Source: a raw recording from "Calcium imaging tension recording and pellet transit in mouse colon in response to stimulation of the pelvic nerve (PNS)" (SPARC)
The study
The authors stimulate the pelvic nerve of colons excised from adult mice and record calcium in enteric cells, muscle tension and pellet transit, to determine the effects on colonic motility. The colon was flushed and perfused with oxygenated Krebs-Ringers at 35 degrees.

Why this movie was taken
It is one of many recordings of calcium and movement in the middle colon; others image interstitial cells of Cajal (Kit-GCaMP6f) or nitrergic neurons (nNOS-GCaMP6f). Here GCaMP6f is in cholinergic myenteric neurons and GCaMP3 is widely expressed, muscle included. Both report calcium in the same grey channel (brighter when calcium rises), so colour cannot separate the cell types. Single-panel widefield view, gamma 0.8, one contrast throughout. 479 frames, each the mean of 5, cover about 120 s (about 0.25 s per frame) if 0.05 in the file name means seconds per raw frame. Stimulation is 20 Hz for 10 s; its onset is not given. The scale is uncertain. Movement and bleaching are not corrected, so tissue shift or focus change can alter brightness. The recording was not chosen for its content and may be uneventful.

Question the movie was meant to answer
Do calcium signals or tissue movement in the middle colon change during the recording with pelvic nerve stimulation, and if so when, where and in which cells?

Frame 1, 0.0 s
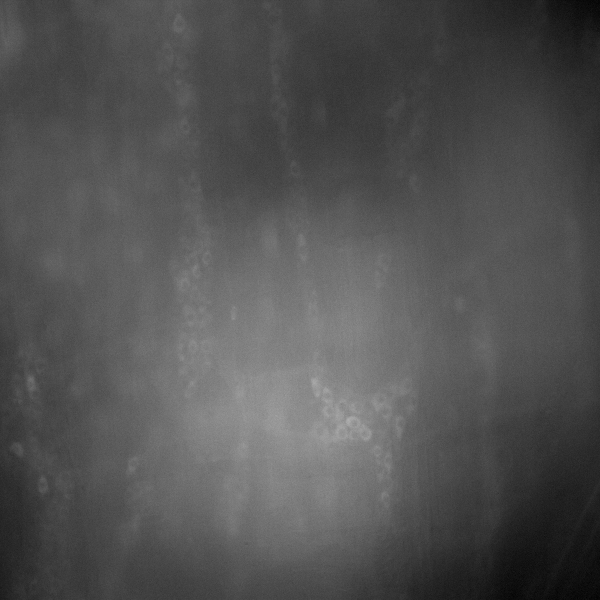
The myenteric plexus is the colon's local motor circuit, a network of ganglia lying between the circular and longitudinal muscle layers. Here its neurons form narrow chains that widen into a densely packed ganglion in the close-up. Many cell bodies appear as rings because GCaMP fills the cytoplasm but is largely excluded from the nucleus. They are probably mostly cholinergic neurons carrying GCaMP6f, although the widespread GCaMP3 could label other cells. The diffuse glow and faint striations between ganglia probably come from muscle, partly out of focus.

From other work, pelvic parasympathetic axons release acetylcholine onto nicotinic receptors of enteric neurons. Excitatory motor neurons then contract the muscle through acetylcholine and tachykinins, while inhibitory neurons relax it through nitric oxide and purines. The 20 Hz train asks whether this extrinsic drive recruits the local circuit: spiking would raise calcium in neuronal cell bodies, and muscle calcium entry would brighten the tissue and move it.

For now the frame gives a starting reference, with most somata only slightly brighter than their surroundings and a few in the dense ganglion standing out. Those few may hold more calcium, express more sensor or simply lie in better focus. One frame cannot show whether the neurons are firing or the muscle is quiet.

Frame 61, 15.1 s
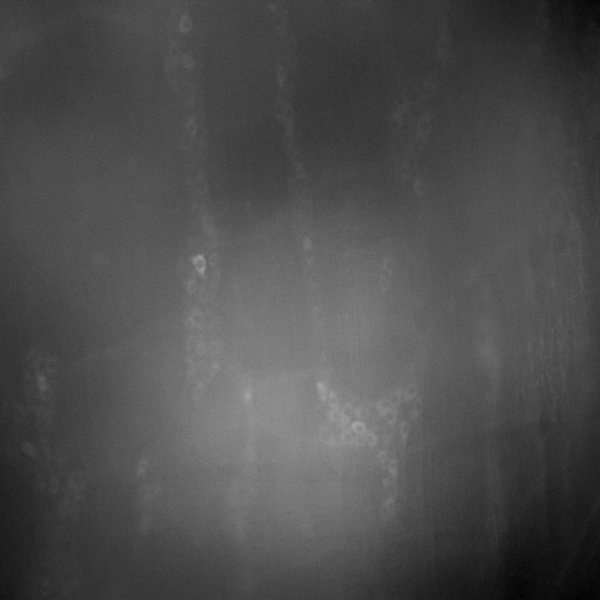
The circular muscle fires two calcium waves that sweep across the plexus, while the wall slides and returns and two myenteric neurons brighten. Thin streaks parallel to the chains light up on the dark-corner flank at about 3.5 s, spindle cells follow beside the dense ganglion by 5 s, and the far flank brightens by about 6.5 s. A second wave takes the same route from 9.8 to 12.3 s. These are probably circular muscle cells, since mouse colonic ganglia usually lie along that layer. In other mouse colons such waves coincide with small phasic movements that persist in tetrodotoxin and are attributed to interstitial cells of Cajal (PMC11937701).

The chains slide toward the dark-corner flank, peak near 9.5 s at about a tenth of the field width, and return by 15.1 s. One excursion spans both waves, so pull from neighbouring wall probably contributes.

By 12.6 s one neuron in the left-hand ganglion shines well above its dim, similarly sharp neighbours, and is still visible at 15.1 s. A soma in the narrow chain beside the dense ganglion flashes from about 12.6 to 13.6 s. Both are probably real calcium rises; synaptic input, stretch or spontaneous activity could cause them. Most somata show no recruitment.

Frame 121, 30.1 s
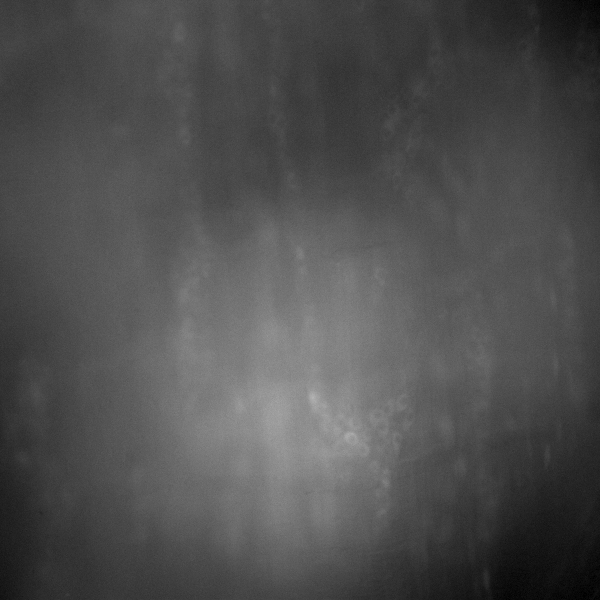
The circular muscle keeps a regular rhythm: a calcium wave crosses the plexus about every 6.2 s, always starting on the dark-corner flank. Waves begin there at about 16, 22 and 28.4 s and take roughly 3 s to reach the far flank; the last has passed the centre by 30.1 s. The second is strongest, lighting long rows of cells beside the dense ganglion and then scattered elongated cells on the opposite side at 25.1 s. This rate, near ten per minute, matches the phasic activity of other mouse colons, which is attributed to interstitial cells of Cajal and persists in tetrodotoxin (PMC11937701).

Movement follows the waves only loosely. The chains stay still through the first wave, slide toward the dark-corner flank from about 20 s, before the second reaches it, peak at 25.1 s and return by 30.1 s. Contraction in neighbouring wall ahead of the arriving wave could pull them.

The bright neuron in the left ganglion has dimmed by 17.6 s and stays dim in focus at 20.1 s, supporting a real calcium transient. One soma at the dense ganglion's edge brightens briefly at 17.6 s. Myenteric activity is otherwise sparse.

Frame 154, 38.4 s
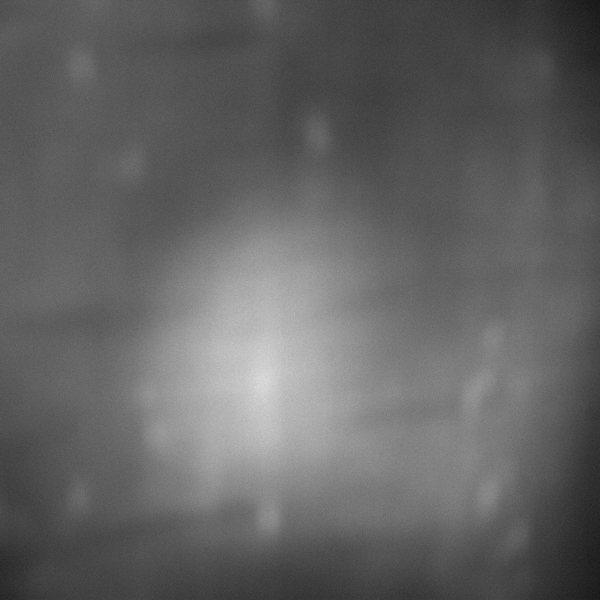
The colon wall begins its largest movement so far, probably the start of a neurogenic contraction, and single-neuron firing precedes its fast phase. On the dark-corner side of the dense ganglion, one soma in the next chain jumps from indistinct to bright at 31.6 s, fades, and flares again at 33.1 and 34.4 s as neighbours brighten. The chain was in similar focus just before, so a cell-specific calcium rise is likely. In other mouse colons, early-responding cholinergic neurons fire within 1 s of pelvic stimulation and before movement (PMC11937701).

The ganglia drift away from the dark corner from 30.1 s and accelerate after 32.9 s, travelling nearly half the field width by 38.4 s. Elongated muscle cells light up on the dark-corner flank near 34.5 s, when the rhythm predicts its next wave. The ganglia move away from them, so that local wave does not explain the pull.

By 37.2 s the plexus has left focus, and by 38.4 s the whole field has brightened by about a third within 1.2 s. Muscle calcium entry fits; thickened wall could add to it. Three companion recordings also begin moving or brightening between about 31 and 38 s. This favours a response to the stimulus, probably delivered near 30 s, though no mark shows it.

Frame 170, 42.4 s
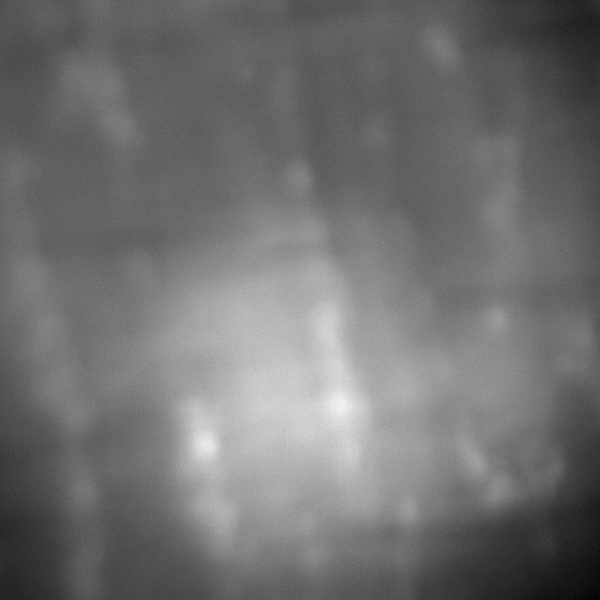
The colon wall reverses: having been pulled away from the dark corner, it is swept back across the ganglion chains toward it and beyond its starting point. The blurred ganglia and a looped structure travel together over roughly two-thirds of the field width in 4 s, fastest from about 39.7 to 41.7 s. They then slow, with movement along the chains added by 42.4 s as the chains tilt. If the chains run with the circular muscle, this is travel along the colon's length, so a neighbouring segment or longitudinal muscle could pull, or the first pull could be recoiling.

The tissue brightens in two steps. Light from all parts of the field peaks near 39.2 s, falls until 41.4 s and climbs again by 42.4 s. The glow's fixed position probably marks stronger illumination, and one cluster brightens as it passes through. Fixed illumination cannot explain a rise and fall everywhere, so muscle calcium or changing wall thickness is needed. Striations crossing the chains suggest longitudinal muscle, though fast sideways travel would smear objects the same way.

By 42.4 s two chains are sharper, each with a bright spot, perhaps a soma. Refocusing and the glow could produce these, so firing is not yet shown.

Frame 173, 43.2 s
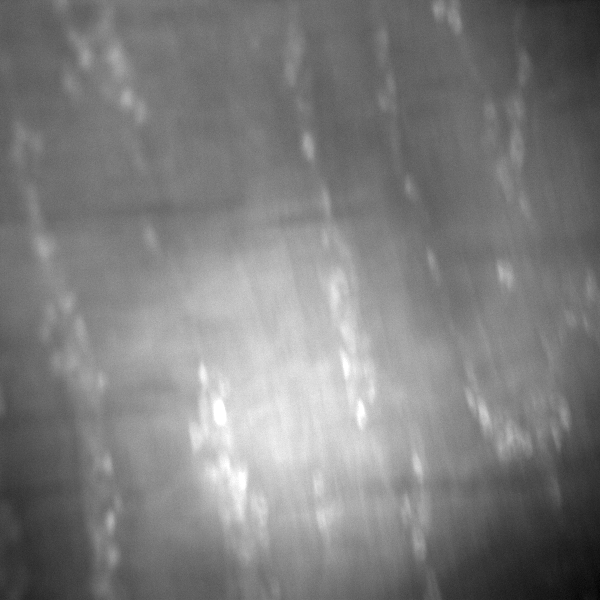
Myenteric neurons are recruited across the plexus as it returns to focus, the first broad neuronal response in this recording. Somata along every visible chain shine far above their surroundings. Outside the central glow, the brightest soma-like spots have about four times the local contrast of the quiet opening, and spots above a fixed brightness rise from about 4 to more than 50. Movement during the exposure stretches the cells, which should lower their contrast, and diffuse muscle light would raise background rather than outline somata. Refocusing alone is insufficient, because the same plexus in sharp focus earlier was much dimmer. In other mouse colons, most responding cholinergic neurons fire during the contraction itself (PMC11937701).

The ganglia sharpen mostly within a quarter-second, then drift along their chains, a turn from the earlier movement across them. Contraction and recoil would look alike. Fine striations parallel to the chains appear by 43.2 s; they may be circular muscle bundles, although movement along the chains would draw out similar streaks. Light across the field is already about half above its opening level, so muscle calcium is probably rising with the neurons.

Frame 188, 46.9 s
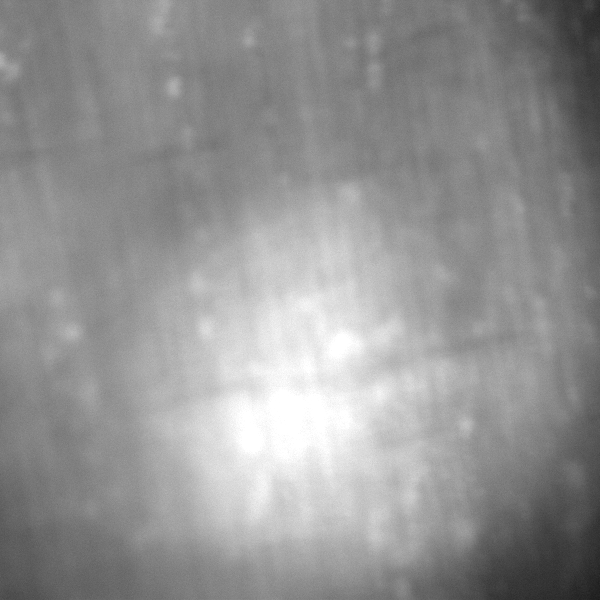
The muscle goes on loading with calcium while the recruited plexus drifts out of focus. Light across the field climbs from 43.2 to 46.9 s, to about 1.8 times its opening level. Brief pulses ride on the climb, usually 0.5 to 1 s apart and affecting much of the field together. Smooth wall movement explains neither the pulses nor a rise in every region. In other mouse colons, rapid oscillations near 2 Hz ride on the slow neuronal response during neurogenic contractions (PMC11937701). Frames are too sparse here to fix the true rate. Striations running roughly along the chains brighten from 46.2 s, probably circular muscle.

The tissue slides along the chains until about 44.4 s, then mainly across them, away from the dark corner, and slows. The wall's depth probably shifts as it does so, because somata soften.

Many somata outside the glow still stand out at 44.4 s. Their contrast falls by about 40 per cent by 46 s, but defocus accounts for at least part, so their firing cannot be timed. One probable neuron in the glow brightens between 45.2 and 45.7 s while neighbours blur and stays bright at 46.2 s; firing is plausible, with added light from the glow.

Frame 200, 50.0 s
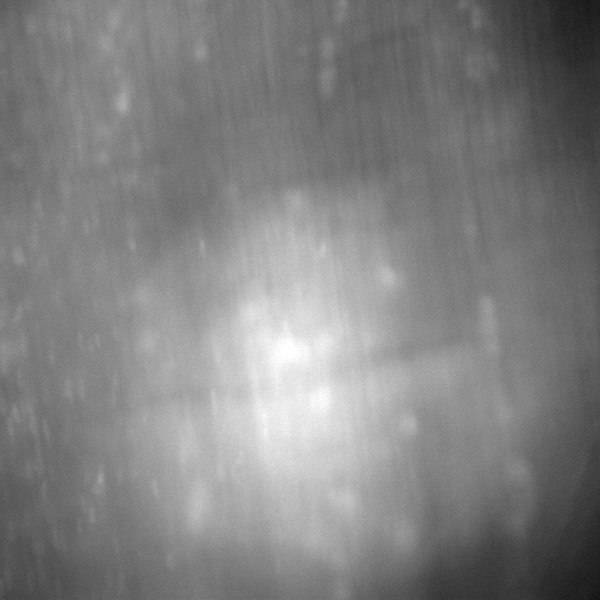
The muscle calcium rise reaches its peak and begins to fade, with a wave of circular muscle activity probably crossing the plexus on top of it. Light from the whole field is highest near 47.4 s, almost twice its opening level, and still pulses at roughly 0.5 to 0.8 s intervals. Narrow elongated cells, probably circular smooth muscle, sharpen within and beside the glow by 47.9 s. Those on the flank toward the dark corner fade first, and similar cells light up on the opposite flank from about 48.5 to 49 s and persist at 50.0 s. The phasic waves before the contraction took the same direction, so that rhythm may continue within it, though a tilting focal plane could also expose the cells in turn.

The ganglia drift toward that later flank but slow after 48 s, moving much less than the activity does. Three companion recordings peak between 48.7 and 49.5 s, so this maximum is probably part of a stimulus-timed response.

One probable neuron inside the glow stays bright but partly saturated. Somata elsewhere are soft and mixed with bright muscle cells, so the state of the recruited neurons cannot be read here.

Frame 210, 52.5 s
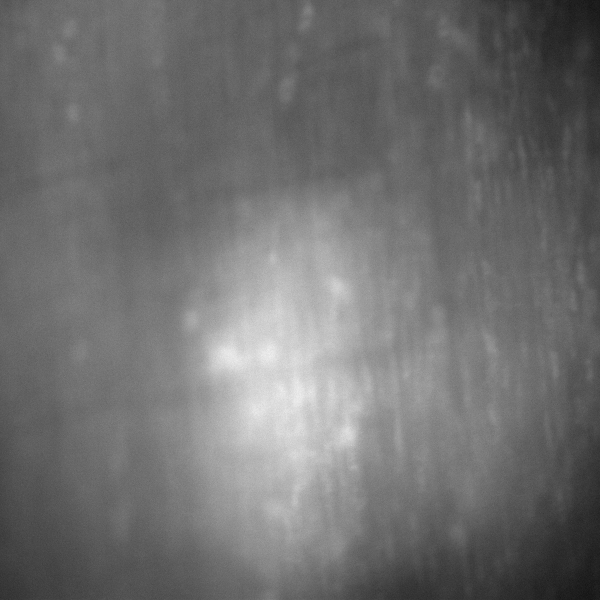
The muscle's calcium level declines from its peak while a second sweep of circular muscle activity starts from the dark-corner side. Elongated cells fade on the far flank by about 50.7 s. Similar cells appear on the dark-corner flank at 51.7 s, multiply by 52.0 s and reach into the glow by 52.5 s. The previous sweep crossed in the same direction about 5 s earlier, close to the interval of the phasic waves before the contraction, which supports a pacemaker-driven rhythm. Somata stay similarly soft while these cells appear, so refocusing alone explains the sequence poorly.

Faster pulses ride on the decline: light rises and falls over much of the field, peaking near 50.7 and 51.5 s. The dim moment at 51.2 s lies between two of them, so it is not simply relaxation on one side.

The ganglia slide away from the dark corner, faster from about 51 s, before the new cells are clear. Contraction elsewhere or continuing recoil could be pulling them.

The bright probable neuron and a close neighbour dim somewhat near the glow's edge, while another soma brightens on entering it, so position accounts for much of this change. No fresh neuronal recruitment is evident before the sweep.

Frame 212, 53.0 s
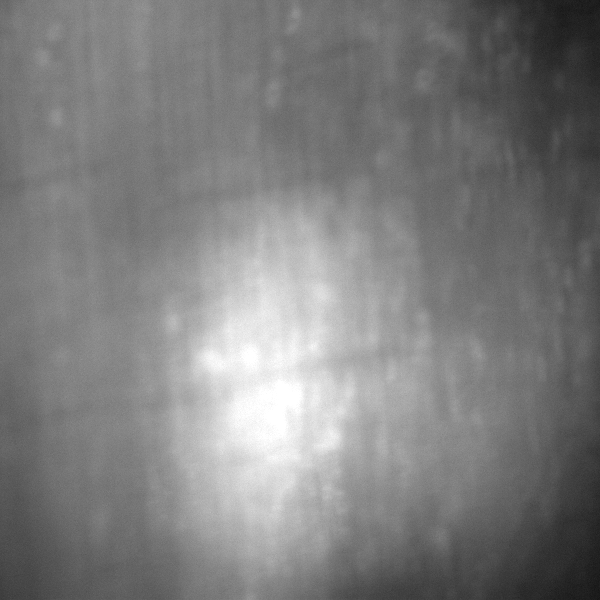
A rapid muscle calcium pulse rises over the plexus as the second, slower sweep passes through it. The light climbs across much of the field in half a second, most strongly in the central glow and less toward the flanks. The ganglia slide too slowly and steadily to produce this. Several such pulses have occurred since the brightest moment near 47.4 s, so this one belongs to the fast train rather than marking the slow 5 to 6 s rhythm by itself. Shared excitatory drive to the muscle, or fast coupling between muscle cells, could make it nearly synchronous.

Elongated cells, probably circular smooth muscle, soften on the dark-corner flank as others show within the glow, so the slow sweep probably continues toward the far flank. A depth change could soften the flank cells too.

Dark lines crossing the chains stand out more; they may be creases forming as the circular muscle shortens, or vessels silhouetted against the brighter muscle.

Two probable neurons stay bright in the glow, and one brightens with its surroundings. Muscle light behind them could explain this, and somata outside the glow show no clear further rise.

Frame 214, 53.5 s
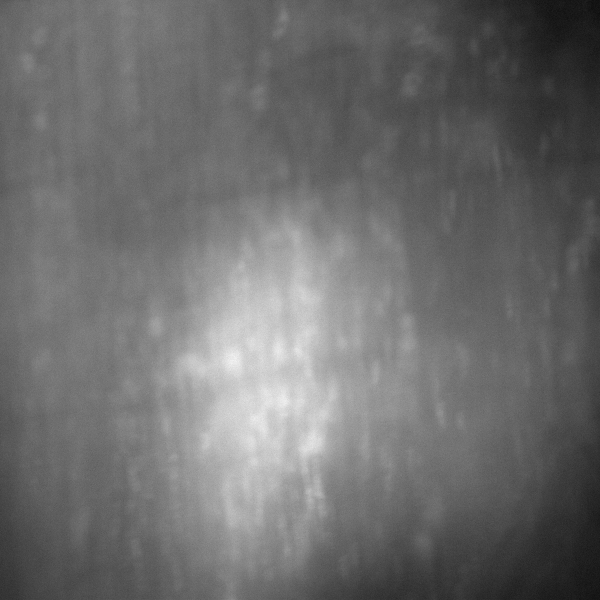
The rapid calcium pulse collapses across the muscle, while the slower sweep reaches the flank away from the dark corner. The central glow and the diffuse light over the rest of the field fall at each step from 53.0 to 53.5 s, far faster than the steady slide of the ganglia could explain. Muscle calcium is probably dropping back together over a wide area, having risen just as quickly in the preceding half-second.

As the haze drops, small elongated cells, probably circular smooth muscle, stand out inside the glow, then on the far flank by 53.5 s. The sweep near 48 s followed the same order, but lower background or a small depth change could also expose these cells.

The dark lines crossing the chains fade with the glow. Creases relaxing would fit, as would vessels losing their bright backing or focus.

The two bright probable neurons travel with the tissue and dim alongside the muscle, so some of their brightness may be background light. No separate new recruitment is evident.

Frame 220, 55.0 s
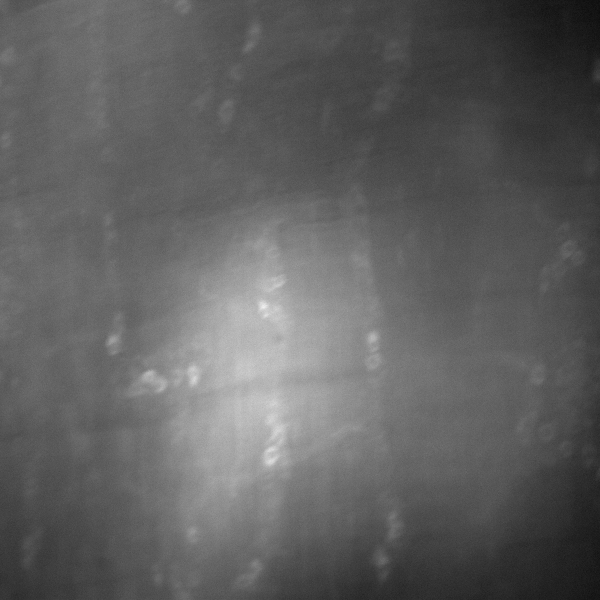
The circular muscle goes on clearing its calcium, and the wall shifts in depth so that the myenteric plexus returns to focus. The elongated cells blur and vanish by about 54.2 s, while the glow dims through 55.0 s, interrupted by a brief rebound near 54.0 s, probably another fast pulse. Over the same second, somata across the field sharpen into rings, confirming that the focal plane has moved, probably from circular muscle to the plexus. Faint striations crossing the chains by 55.0 s could be longitudinal muscle. Some of the earlier appearance and loss of muscle cells may therefore reflect depth as well as calcium. The ganglia still slide steadily away from the dark corner, so the wall has not settled.

The bright probable neurons keep standing out as the muscle dims. The brightest somata, now in focus, have nearly twice the local contrast seen in the quiet opening, so some of the recruited neurons probably still hold raised calcium. It is less than at 43.2 s, when even blurred cells were brighter. A third bright spot blurs away, probably lying at another depth.

The dark lines sharpen as the glow falls, so bright backing alone does not explain them; vessels or folds near the plexus are likelier.

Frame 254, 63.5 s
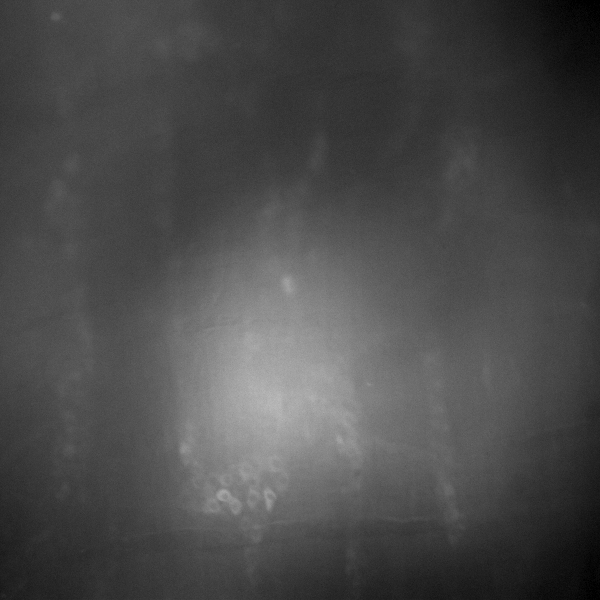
The contraction's muscle drive changes into a slower train of pulses, while the wall keeps travelling. The diffuse light sinks almost to its opening level by 57.0 s, then jumps across the field at about 57.5, 58.6, 60.0, 61.3 and 62.8 s. Each jump rises within about half a second and fades before the next. Fine striations crossing the chains strengthen with each pulse, while bands along the chains scarcely do. If the chains follow the circular muscle, the longitudinal layer is therefore firing, with circular activity largely spent. Movement does not follow the pulses, so tissue shift is an unlikely source.

The ganglia slide along their chains throughout, but their sideways drift away from the dark corner stops near 57.7 s and reverses. Ganglia in neighbouring chains keep similar spacing, so this patch is carried along by recoil or distant pull rather than visibly shortening.

The plexus blurs from 59.2 to 62.0 s, then a dense ganglion sharpens into many rings by 63.5 s. Four somata in one row were already visible at 56.5 s, so the additional neighbours are better explained by depth than by sudden recruitment. Two bright cells in the chain on the dark-corner side fade as they leave the glow and blur.

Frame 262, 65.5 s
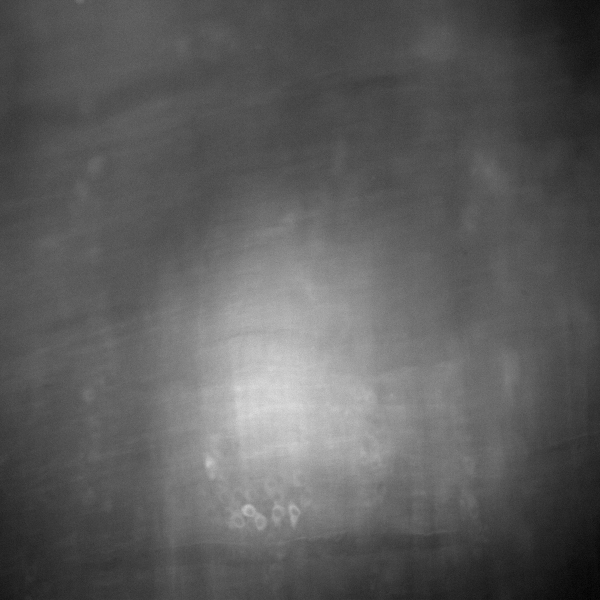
The longitudinal muscle fires two more pulses of its train, with little sign that neighbouring neurons follow. Light rises across the field at about 64.0 s, subsides by 64.8 s and rises more strongly to 65.5 s, especially around the central ganglion. Fine striations crossing the chains appear with each pulse, probably longitudinal muscle bundles if the chains follow the circular layer. Broader bands parallel to the chains also show at 65.5 s, so both layers may take part. The spacing, about 1.5 s, continues the sequence that began at 57.5 s and is much faster than the phasic waves seen before the contraction.

The dense ganglion's ring-shaped somata stay fairly sharp, so refocusing alone explains these pulses poorly. The somata show no clear shared rise, and their contrast is back near the level of the quiet opening, so the broad neuronal recruitment has probably ended while the muscle still pulses. One cell at the ganglion's edge brightens by 65.3 s; firing or a small depth change would fit. The neighbouring chain toward the dark corner blurs, suggesting that the wall tilts.

The ganglia slide steadily along and across their chains without speeding up at either pulse.

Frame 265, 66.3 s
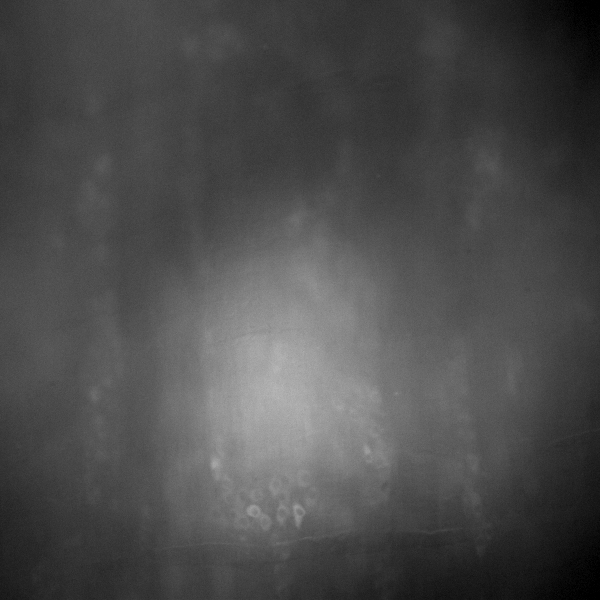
The muscle clears calcium quickly after its latest rise, most visibly in the probable longitudinal layer. The striations crossing the chains are mostly gone by 65.8 to 66.0 s, and the diffuse light falls across the field through 66.3 s, while faint bands parallel to the chains remain. The ganglion's ring-shaped somata stay sharp throughout, so this rise and fall, each under a second, is better explained by calcium than by refocusing, although a small depth change could help remove the striations. The ganglia drift gently across their chains toward the dark corner, with almost no slide along them and no obvious jerk, suggesting that this bout produced little local shortening.

On the ganglion's flank nearer the dark corner, one probable neuron brightens between 65.8 and 66.0 s and stays bright as the background falls. Firing is plausible, but slight refocusing could contribute. It appears after the muscle has begun to dim, so it is unlikely to have started this bout. Other somata become clearer as haze lifts, without evident shared recruitment.

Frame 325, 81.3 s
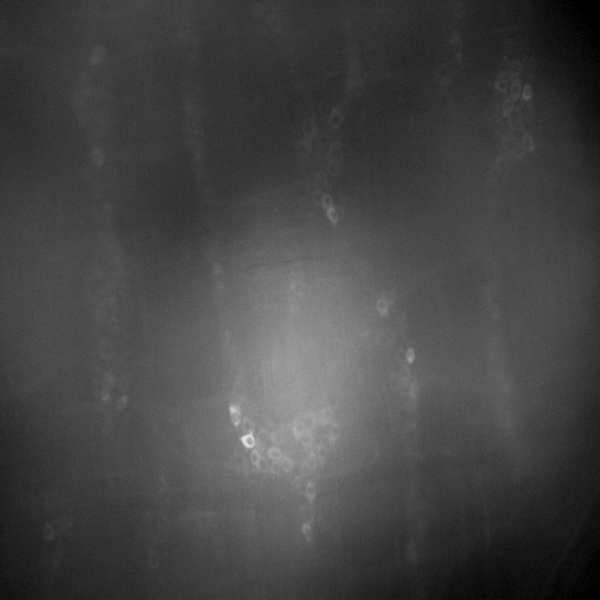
The circular muscle's slow phasic rhythm returns as the contraction ends, and one myenteric neuron probably fires near the end. After a last weak pulse near 67.0 s the tissue is quiet until about 71 s. A broad brightening then crosses from the dark-corner side at 71.3 s to the far flank by about 73 s, although defocus hides single cells. A second crosses from 77.6 to 79 s, now with spindle cells visible on the dark-corner flank. The interval is again about 6 s, as before the contraction, so the pacemaker-driven pattern has resumed.

The wall also shifts in depth: the plexus blurs from 68.8 s, is almost lost at 73.8 s and returns by 78.8 s. From about 70 s the ganglia slide back along their chains, and slightly toward the dark corner, probably as the wall recoils.

From about 80 s, a soma on the dense ganglion's edge far from the dark corner changes from an ordinary ring to by far its brightest cell at 81.3 s. Neighbours stay comparably sharp and dim and the glow does not rise, so a cell-specific calcium increase fits best. The cell next to it in the row was already bright at 78.8 s. Two cells in the adjoining chain also stand out by 81.3 s, but that chain is sharpening.

